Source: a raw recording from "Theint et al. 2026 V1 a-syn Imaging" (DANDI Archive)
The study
Lewy body dementias involve alpha-synuclein aggregates in cortical neurons and impaired visual perception. Thy1-jRGECO1a mice were injected in primary visual cortex (V1) with alpha-synuclein pre-formed fibrils, which seed aggregates, or a control solution, then imaged awake through a cranial window over the following months.

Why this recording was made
It is one of many, collected to compare spontaneous and visually evoked activity. Mouse 432, awake and head-fixed, was filmed 3 months after injection; the file does not say which injection. Two-photon imaging of upper-layer V1. Left: fluorescence of jRGECO1a, a red calcium indicator that brightens when neurons and their processes fire; it does not report aggregates. Right: dF/F in the same field, against each pixel's 30th percentile, black 0% to white +105%; faint flickering grain is photon noise. By protocol, gratings in one of 8 directions were shown to the opposite eye for 1 s, with 3 s gray between; onset times and directions are not in the file. The excerpt runs 0 to 59.6 s, 150 frames 0.4 s apart, each averaging 4 raw frames (10 Hz). Pixels are 1.1 µm. Frames were rigidly aligned; motion in depth remains, bleaching is uncorrected, and both panels are smoothed.

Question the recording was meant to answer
Which V1 neurons and processes change fluorescence during grating presentation, when, and how strongly?

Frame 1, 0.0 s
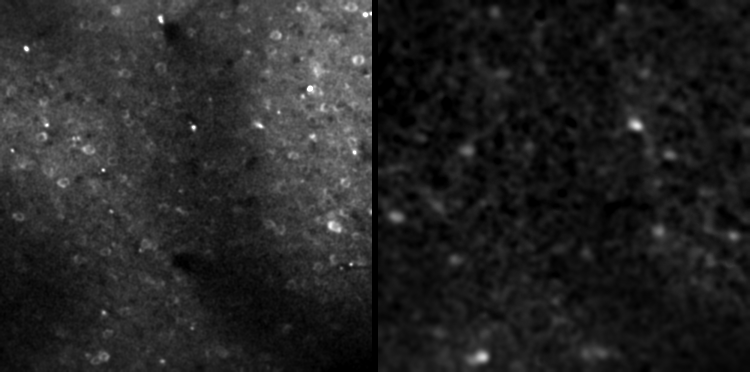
These are upper-layer neurons in the primary visual cortex of an awake mouse, probably mostly excitatory pyramidal cells, to which Thy1-jRGECO1a lines mainly restrict expression [PMC6181368]. Many cell bodies appear as rings because jRGECO1a fills the cytoplasm and is largely kept out of the nucleus. The glow between them is neuropil, a mesh of dendrites and axons. Blood vessels hold no indicator, so the dark holes and broad dim bands are probably vessels and their shadows. The small, intense puncta may be indicator accumulated in lysosomes, known for these mice [PMC6181368], or brightly filled processes; brightness alone does not mean firing.

Spikes open voltage-gated calcium channels. In V1 of anaesthetised Thy1-jRGECO1a mice the signal halves in about 0.1 to 0.2 s after a response [PMC6181368], so a cell that stays bright over several frames is probably still firing. Many V1 neurons prefer particular grating directions, so each grating should recruit a different subset. The wider study asks whether alpha-synuclein aggregates disturb this, but this animal's injection is unknown.

At the start, a handful of cells stand out, several matching ringed somata, including a pair near the lower edge. The strongest is a compact body with a faint strand beside it, possibly its dendrite. The neuropil is also raised across the field, by about 8%, so these cells fire within some shared activity; whether a grating is on cannot be told.

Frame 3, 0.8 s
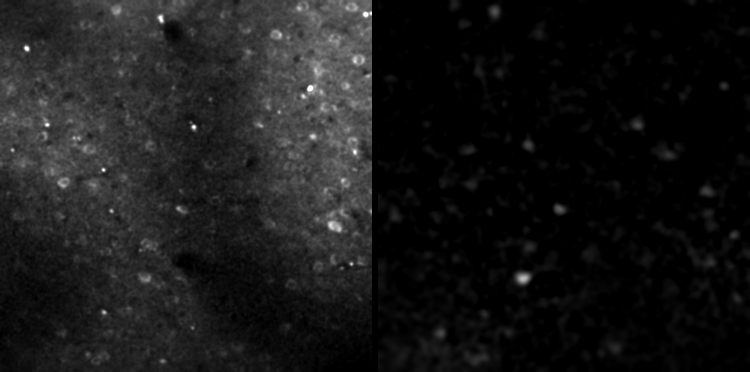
A short shared surge reaches the whole field and then collapses, while the leading neurons change within it. The compact body that led at the start dims over both steps, as expected when firing stops and calcium is pumped out and buffered. The pair near the lower edge also fades.

At 0.4 s the neuropil rises almost everywhere, to about 12% and most on the lower right, which suggests a common rise in synaptic input. Over it a small, elongated body in the central dim band jumps up, with somata at the upper edge and another group at the lower edge; the elongated body is already falling by 0.8 s, suggesting a brief burst. A ringed soma just left of the lower dark vessel fires in the same step and stays high at 0.8 s, so it probably kept firing longer.

The neuropil drops to baseline almost everywhere at 0.8 s. That fits the end of the shared input, although slight movement in depth could add to so uniform a fall. Either a grating response or a spontaneous population event would look like this, because the onset time is unknown.

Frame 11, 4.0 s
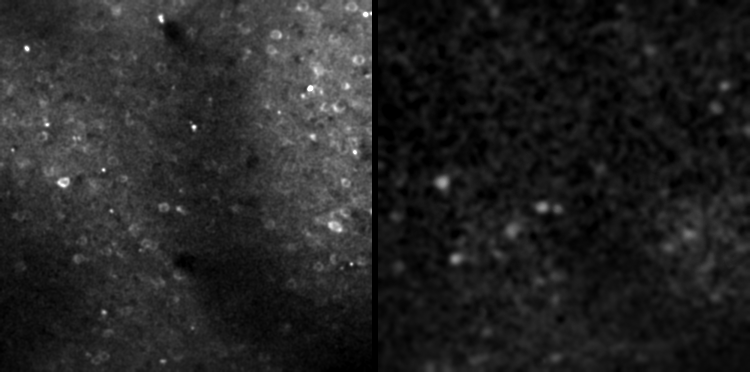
The network goes almost silent and then re-engages through a changing cast of neurons. By 1.2 s the ringed soma by the lower vessel has lost nearly all its signal, and cells and neuropil are low together until 2.0 s. Its firing probably stopped, but a drop this fast and shared may also include movement in depth.

From 2.4 s the neuropil recovers, consistent with returning synaptic input, though refocusing could contribute. Different somata lead at 2.4, 2.8 and 3.6 s, most fading within a frame or two, as expected for brief bursts.

At 4.0 s several cells rise together: a ringed soma on the left now outshines its resting ring, and the elongated body in the central dim band fires again alongside a ringed neighbour. Neuropil is raised in a patch on the lower right, so local input may be stronger there. This could be an early grating response, but spontaneous co-activity fits equally well; the preceding turnover outlasts a single 1 s grating.

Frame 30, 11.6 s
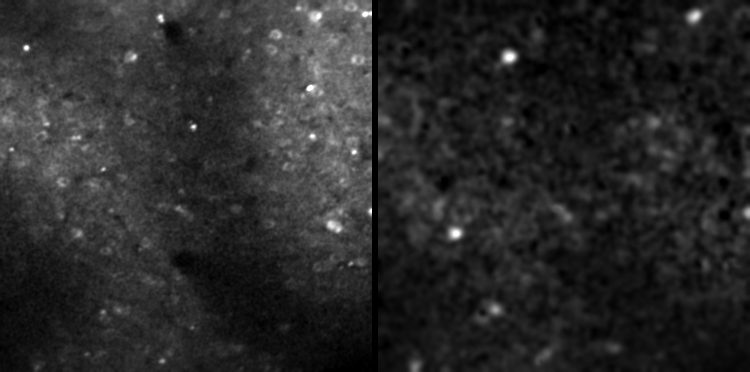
The network passes through two strong shared episodes, near 5.6 and 8.0 s, and then returns to a scattered set of cells. At 5.2 s three adjacent somata just left of the lower vessel rise sharply with weaker neighbours, while neuropil rises across the field. Shared synaptic drive probably recruited them together; such intense rises in a few touching cells are hard to blame on depth motion. By 6.4 s they are back near baseline.

At 7.6 to 8.4 s neuropil rises again almost everywhere, to about 14% and most on the lower right. The ringed soma on the left that fired at 4.0 s flares strongly, with two bodies in the central dim band and a lower-edge soma. The tissue also smears around 7.6 and 8.8 s, so the animal probably moved and arousal may add to this surge.

An upper-right soma fires from 5.6 to 6.8 s and again from 9.6 to 11.6 s, each time for longer than the indicator alone would last. From 9.6 s two left-side somata stay raised too, and lower down a pair of touching neurons takes turns.

The 8.0 s surge falls 4 s after the last, as the grating cycle predicts; the 5.6 s one does not, so spontaneous co-firing remains likely there.

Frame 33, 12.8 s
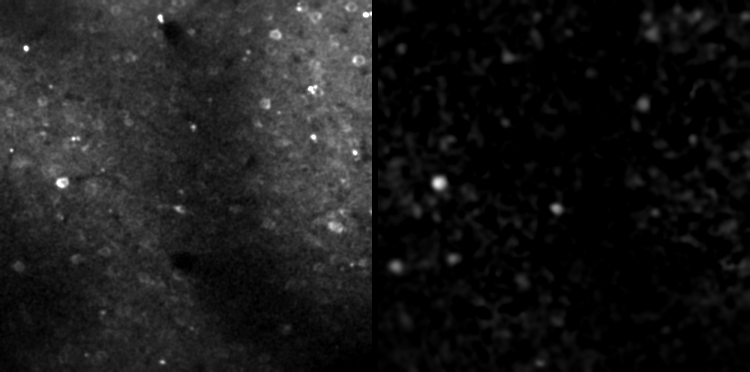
The largest shared surge so far sweeps the field at 12.0 s, just as some earlier leaders switch off. Neuropil rises almost everywhere, to about 15% and more than 20% on the lower right, and five or six close-set somata on the right rise within 0.4 s, which suggests shared synaptic input. Most fade by 12.4 s, but the uppermost stays raised through 12.8 s, so it probably fired longer.

On the left, the ringed soma that fired at 4.0 and 8.0 s goes from a dim ring at 11.6 s to the brightest cell at 12.0 s. It stays at the top of the display at 12.4 s and then weakens, consistent with a strong burst followed by calcium clearance.

At 12.8 s neuropil drops to baseline almost everywhere. Resting rings are slightly smeared at 12.4 s and crisper at 12.8 s, so tissue movement may contribute to this apparent silence. The elongated central body nevertheless brightens against that fall, arguing for renewed firing.

Co-activity at 4.0, 8.0 and 12.0 s fits the grating cycle, each time with the left soma firing and neuropil raised most on the lower right. However, the 5.6 s surge falls outside this rhythm, and the onset times are unknown.

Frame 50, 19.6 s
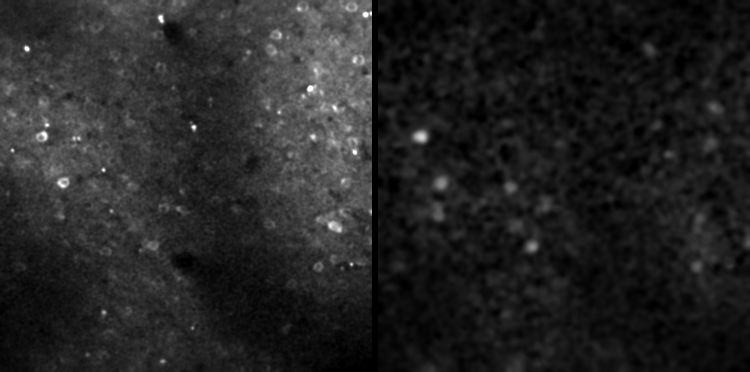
The network alternates between near-silence and brief, widespread re-engagement, now clearly on the grating rhythm. Almost every cell and the neuropil sit at or below baseline at 14.0 and 17.2 s. Many resting rings remain visible then, so gross loss of focus is unlikely, though small depth shifts could deepen the dips.

At 16.0 s neuropil rises broadly, most on the lower right, and somata fire over it, including one at the right edge. Three were already bright at 12.8 s: the strong left soma, the elongated central body and a lower-left cell. The left soma peaks one frame later, at 16.4 s. By 17.2 s their signals are gone, as expected when bursts end and calcium clears.

At 19.6 s the neuropil rises again, but the cast differs. A soma above the strong left cell now leads, that cell is weaker, the ring beside the lower vessel joins, and the elongated body is not prominent.

The left soma and lower-right neuropil have now risen together at 4, 8, 12, 16 and nearly 20 s, which strengthens the case for visual drive. Overlapping but changing members could reflect different directions, yet arousal-linked co-firing remains possible.

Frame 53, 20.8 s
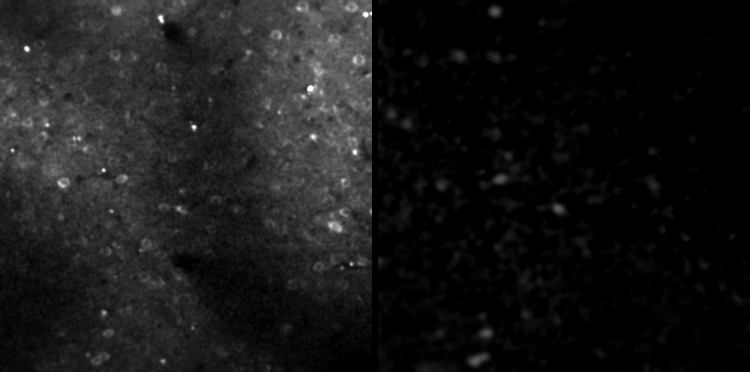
The neurons fire in sequence within this episode, and then the network quiets. The soma that led at 19.6 s is nearly back to baseline by 20.0 s, a fall that calcium clearance alone can explain for this fast indicator. The strong left cell below it peaks at 20.0 s, as the elongated central body and two touching somata near the lower edge flare. The elongated body was therefore recruited late, not left out of this episode. It and the lower-edge pair stay raised at 20.4 s while the left cell fades, and a soma at the upper edge joins. The lower-edge cells, elongated body and upper-edge soma also fired together in the first 0.4 s of the recording, so this is a returning group.

By 20.8 s the neuropil has fallen to baseline or below almost everywhere, most on the right, consistent with waning synaptic input. One ring to the right of the strong left cell brightens by itself as its neighbours stay much the same, so it probably fired late; a slight depth shift cannot be excluded.

The staggering could reflect differing response latencies to one grating. The return of the same group favours tuned visual recruitment over random turnover, but the missing onset times prevent a firm choice.

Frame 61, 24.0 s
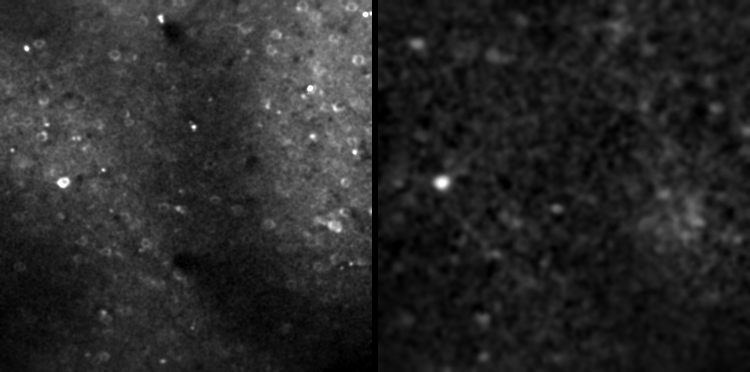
The network moves from near-silence, through firing by a few single neurons, to another shared episode. At 21.2 s almost everything is below baseline. At 21.6 s a soma just below the upper dark vessel and the elongated central body light up; by 22.0 s the soma is intensely bright while neuropil is only modestly raised in the upper half, so a burst in single cells is more likely than a population drive. It fades by 22.8 s, about as calcium clearance predicts. The ringed soma beside the lower vessel then rises modestly, and at 23.6 s a left-side soma, already rising at 22.8 s, and an upper-right soma lead before falling sharply.

At 24.0 s the strong left cell flares and neuropil rises broadly, most in the lower-right patch. A thin strand runs from the cell toward the lower vessel, probably a dendrite. That cell has now been active near 4, 8, 12, 16, 20 and 24 s, which strengthens the case for visual drive. If successive gratings differ in direction, it is probably broadly tuned or follows a shared arousal signal. The 21.6 to 23.6 s bursts fall between these peaks and are probably spontaneous, though delayed or offset responses remain possible.

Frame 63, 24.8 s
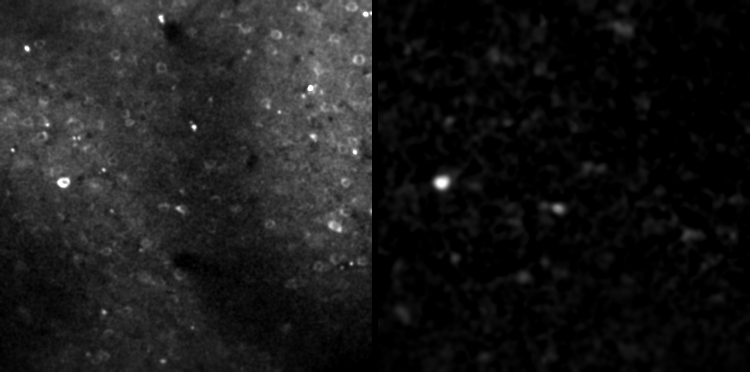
The shared episode holds for a second frame and then collapses, while two neurons keep firing. At 24.4 s the neuropil, including the lower-right patch, is only slightly weaker than at 24.0 s; the strong left cell stays at the top of the display and the elongated central body reaches its peak, so both fire during and after the crest of local input. By 24.8 s neuropil is at or below baseline almost everywhere, but these two remain the brightest cells. jRGECO1a loses half its signal in under 0.2 s, so the left cell's strong signal after 0.8 s probably means continued spiking.

This repeats the previous episode: the same two cells flared at 20.0 s, and a field-wide fall followed at 20.8 s, 4 s before this one. Similar drops at 12.8 and 16.8 s fit too. Such regularity makes random depth drift a weaker explanation and strengthens the case for grating locking, although stimulus-timed movement or stray screen light could also recur on this cycle.

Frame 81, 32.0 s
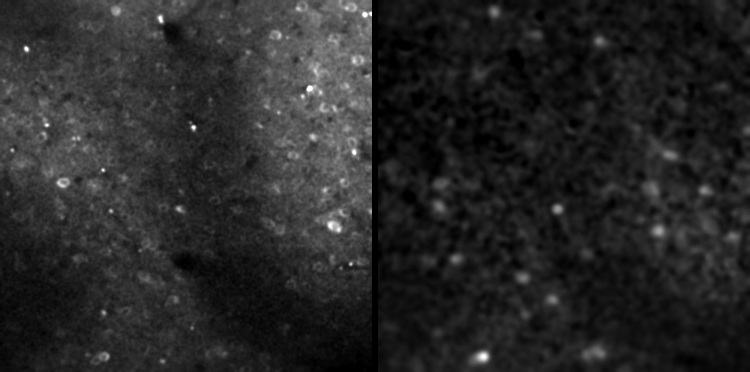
The network keeps re-forming different ensembles. At 25.2 s the soma just below the upper vessel, which burst at 22.0 s, fires with a close neighbour while almost everything else is silent. After near-silence at 26.0 s, the strong left cell reaches the top of the display at 27.2 s, with weaker lower-left partners and the ring beside the lower vessel. It stays high through 28.0 s, probably by continued firing, and by then the elongated central body has flared over a weak neuropil peak. Both fade at 28.4 s. The left cell thus started about 0.8 s ahead of the 4 s rhythm, so a spontaneous burst may have run into a weak visual response.

At 30.4 s one right-side soma bursts very strongly with an upper-right partner. At 30.8 s neuropil rises, most in the upper half, as adjacent somata near the lower vessel fire. This off-beat rise could reflect arousal or slight depth movement.

At 32.0 s the familiar lower-right neuropil patch returns on schedule, with many scattered somata. The lower-edge cell that led at 0.0 s leads again, while the left cell is only weakly raised. Eight gratings of 4 s last 32 s, so a repeating order of directions could explain this, but without onset times it remains a guess.

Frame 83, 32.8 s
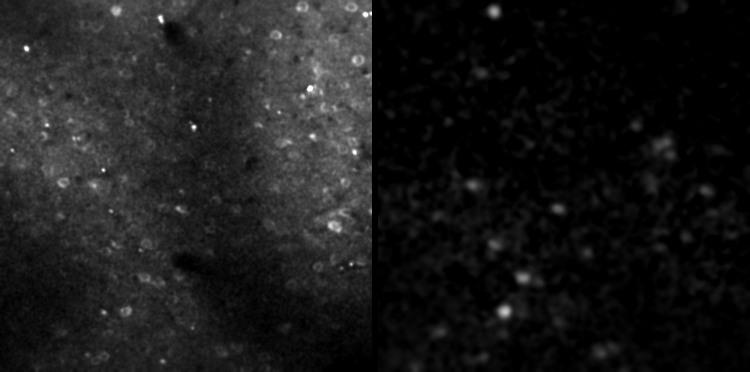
The ensemble turns over within this episode, and then shared activity collapses while a few neurons stay elevated. By 32.4 s the lower-edge leader is fading as the nearby pair brightens, and a soma within the right-side neuropil patch flares and is nearly gone by 32.8 s, consistent with a brief burst. The upper-edge soma peaks at 32.4 s and stays raised, while the elongated central body is elevated throughout, so both probably kept firing.

The same hand-over, from the lower-edge leader to its neighbours, the elongated body and the upper-edge soma, occurred in the first 0.4 s of the recording, 32 s or eight grating trials earlier. This favours one grating direction returning, rather than random turnover.

At 32.8 s neuropil falls to baseline or below, most across the upper half. A lower-left soma nonetheless jumps up; its crisp ring was not evident before, so it may have fired or come into focus as the tissue shifted in depth.

This fall matches the phase of those at 0.8, 12.8, 20.8 and 24.8 s, favouring grating-locked input or movement.

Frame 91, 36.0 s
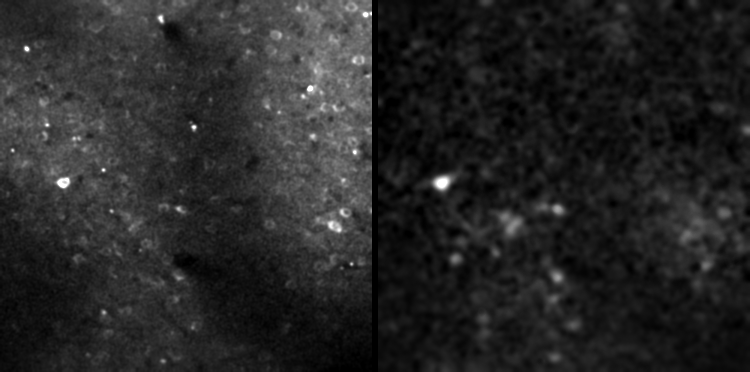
The network falls nearly silent around one strongly firing neuron, then re-engages on the 4 s rhythm. By 33.2 s the lower-left soma is intensely bright while almost everything else is below baseline, so the doubt I raised at 32.8 s now resolves mainly toward real firing rather than refocusing. Its signal declines through 34.4 s, and the broadened shape at 34.0 s suggests that a touching neighbour joined.

Isolated cells then take brief turns: an upper-edge soma on the right at 34.0 s, then two left-side somata and another upper-right cell at 34.4 s. Neuropil stays low, so these are probably spontaneous bursts.

From 35.6 s neuropil recovers broadly, and by 36.0 s the lower-right patch is back. The strong left cell, only modestly raised at 35.6 s, bursts with the elongated central body, a cluster between them and the ring by the lower vessel. This return strengthens the case for visual drive of the local input; the left cell probably mixes such drive with off-beat bursts like that at 27.2 s.

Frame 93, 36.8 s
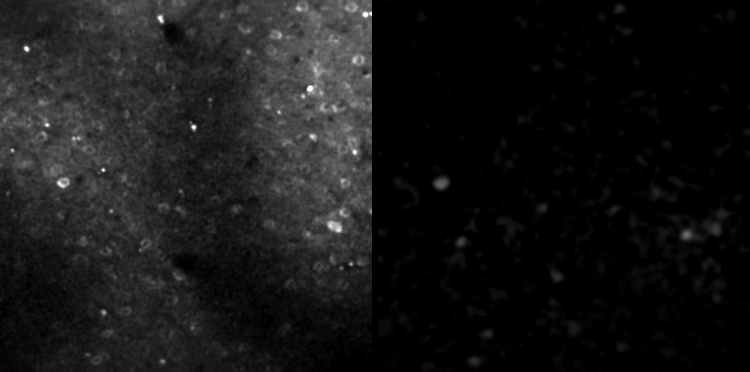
The shared episode ends as most of its neurons stop firing, although some cells in the lower-right patch outlast the surrounding input. The strong left cell dims slightly at 36.4 s and steeply by 36.8 s, so this time it does not keep firing as it did at 24.8 s. The elongated central body fades first, leaving its ringed neighbour briefly stronger, and the cluster between it and the left cell also wanes. On the lower left, signal passes from one soma to another just above it, suggesting a later response.

At 36.8 s neuropil drops to baseline or below almost everywhere, yet two close somata on the lower right stand out, so they probably fired late.

This fall again lands on the 4 s cycle. The resting rings around the left cell keep much the same sharpness through it, so withdrawn input and calcium clearance probably explain most of the drop; a small depth shift could still contribute.

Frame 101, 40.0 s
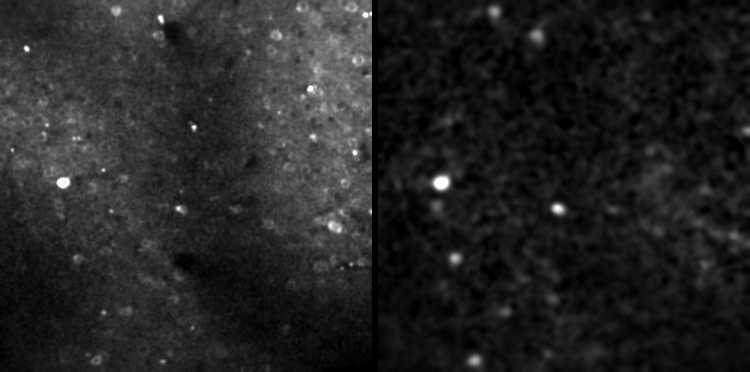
The network passes from silence through solo bursts, then re-engages on the 4 s rhythm. At 37.2 s almost everything is below baseline. From 37.6 s the soma just below the upper vessel, the same one that fired at 22.0 and 25.2 s, is intensely bright, as neuropil rises across the upper half only. It holds through 38.4 s, halves by 38.8 s and then clears, so it probably fired a sustained burst. A soma beside the lower vessel lights only at 38.0 s, and a left-side soma takes over at 38.8 s.

These bursts below the upper vessel all start about 1.2 to 1.6 s after a shared peak, so my spontaneous reading is less certain; a delayed or offset response is possible, though three events cannot show it.

At 39.6 s lower-right neuropil rises modestly while a lower-left soma bursts. By 40.0 s that soma has faded, neuropil peaks, and the strong left cell and elongated central body flare with scattered partners, including a lower-edge soma that also fired at 8.0 s. Their return on schedule favours visual drive.

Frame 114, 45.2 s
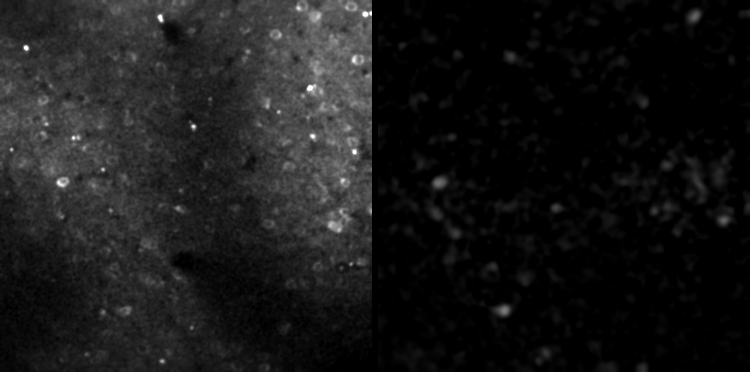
The network falls quiet, fires an off-beat ensemble, then re-engages strongly on the 4 s rhythm with new members. By 40.8 s neuropil is near or below baseline and the strong left cell and elongated central body are much weaker. At 41.6 s the soma just below the upper vessel, seen bursting at 25.2 and 38.0 s, lights up with a stronger neighbour to its left and scattered cells. They are much weaker by 42.4 s, when smeared puncta indicate movement. At 42.8 s neuropil rises in the upper half with a burst at the far left edge; following movement, arousal may contribute.

At 43.6 s three right-side somata lead. At 44.0 s neuropil peaks, most on the lower right, another right-side soma fires very strongly and the left cell flares again. That right-side soma was the uppermost of the cluster that fired at 12.0 s, eight trials earlier. By 44.4 s two of the earlier leaders have faded while the upper-right one persists. The elongated body is not prominent until a weak, late rise at 44.8 s, so it and the left cell do not always flare together. Stable local input with changing cells fits direction-selective recruitment, but remains a guess.

By 45.2 s activity collapses again, leaving weak signals in the left cell, a lower-left soma and the lower-right patch.

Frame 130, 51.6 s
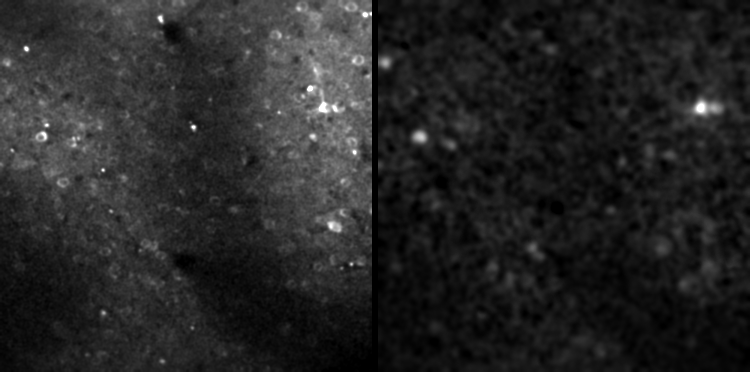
The network fires through isolated cells, gives only a weak, brief shared episode at 48.0 s, then re-engages broadly at 51.6 s. At 46.4 s an upper-right soma bursts strongly, another just below it follows at 46.8 s, and both are near baseline by 47.2 s. The strong left cell flares again by then and holds through 48.4 s, joined by a lower-left partner, so it probably fired repeatedly. Neuropil is low at 47.6 s, rises over the lower half for one frame at 48.0 s and is gone by 48.4 s. Local input therefore keeps the 4 s rhythm, but weakly. At 50.0 s neuropil rises off-beat across the upper half instead.

By 51.6 s neuropil rises almost everywhere, strongest in the upper half rather than on the lower right, so arousal or a depth shift could contribute. A right-side soma beside the bright puncta fires to the top of the display with a close neighbour. A strand above it is probably its dendrite, carrying calcium from back-propagating spikes or local input. A soma above the now-quiet strong left cell also bursts. It is the one that led at 19.6 s, exactly 32 s or eight trials earlier.

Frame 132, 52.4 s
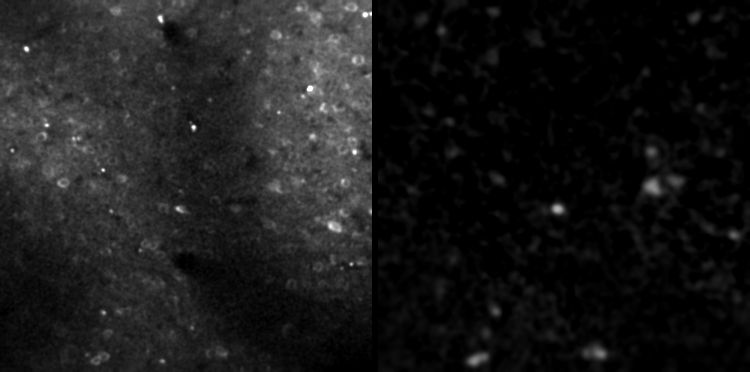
One ensemble hands over to another as the shared input collapses. By 52.0 s the right-side soma that led is much weaker, and its neighbour and the left-side burster are near baseline, as calcium clearance after a brief burst predicts for this fast indicator. In the same step the elongated central body fires with two touching somata and another nearby group along the lower edge, and all hold through 52.4 s, suggesting continued spiking.

At 52.4 s neuropil falls to baseline almost everywhere, yet two adjacent right-side bodies, barely raised before, strengthen, so they probably fired late.

The elongated body and lower-edge somata also flared together near 0, 20.0 and 32.4 s, always on the 4 s phase. At 20 s, eight trials earlier, they followed the same left-side leader as now. Repetition of a whole sequence favours one grating direction returning in a fixed order; shared tuning of these cells is the likely reason. The strong left cell barely joins, though it did at 20.0 s, so it may be driven differently.

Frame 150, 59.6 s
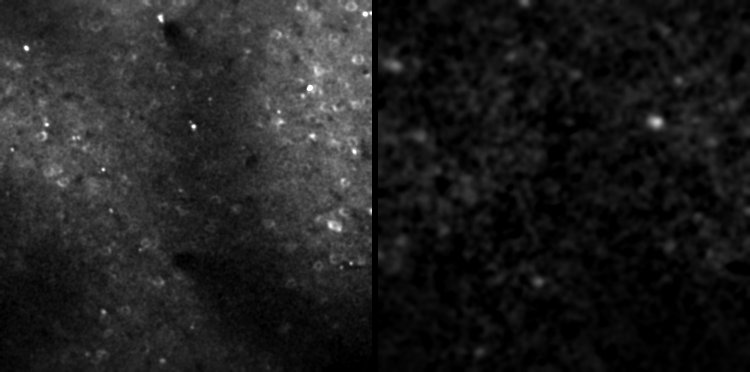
The network falls silent, then briefly re-engages twice on the 4 s rhythm, each time with a different leading neuron. By 53.6 s the elongated central body and its lower-edge partners are near baseline, as calcium clearance predicts. An upper-right soma bursts by itself at 54.0 s and again at 55.2 s, off the beat, and a few weak somata appear at 54.8 s, the clearest at the lower edge.

At 56.0 s neuropil rises broadly and the strong left cell bursts. A thin strand runs from it toward the lower vessel, as at 24.0 s, eight trials earlier; it is probably a dendrite carrying calcium from back-propagating spikes. By 57.2 s that signal is gone and nearly everything is below baseline; depth movement or bleaching may deepen this low, which persists at 58.4 s.

At 59.6 s neuropil rises again, a right-side soma leads, and the ring beside the lower vessel joins modestly. The timing supports visual drive, but this broad rise also fits arousal or a focus shift. Without onset times no single response can be assigned to a grating, yet the 4 s recurrence and the return of the same groups after 32 s make grating drive the best explanation of the shared episodes.

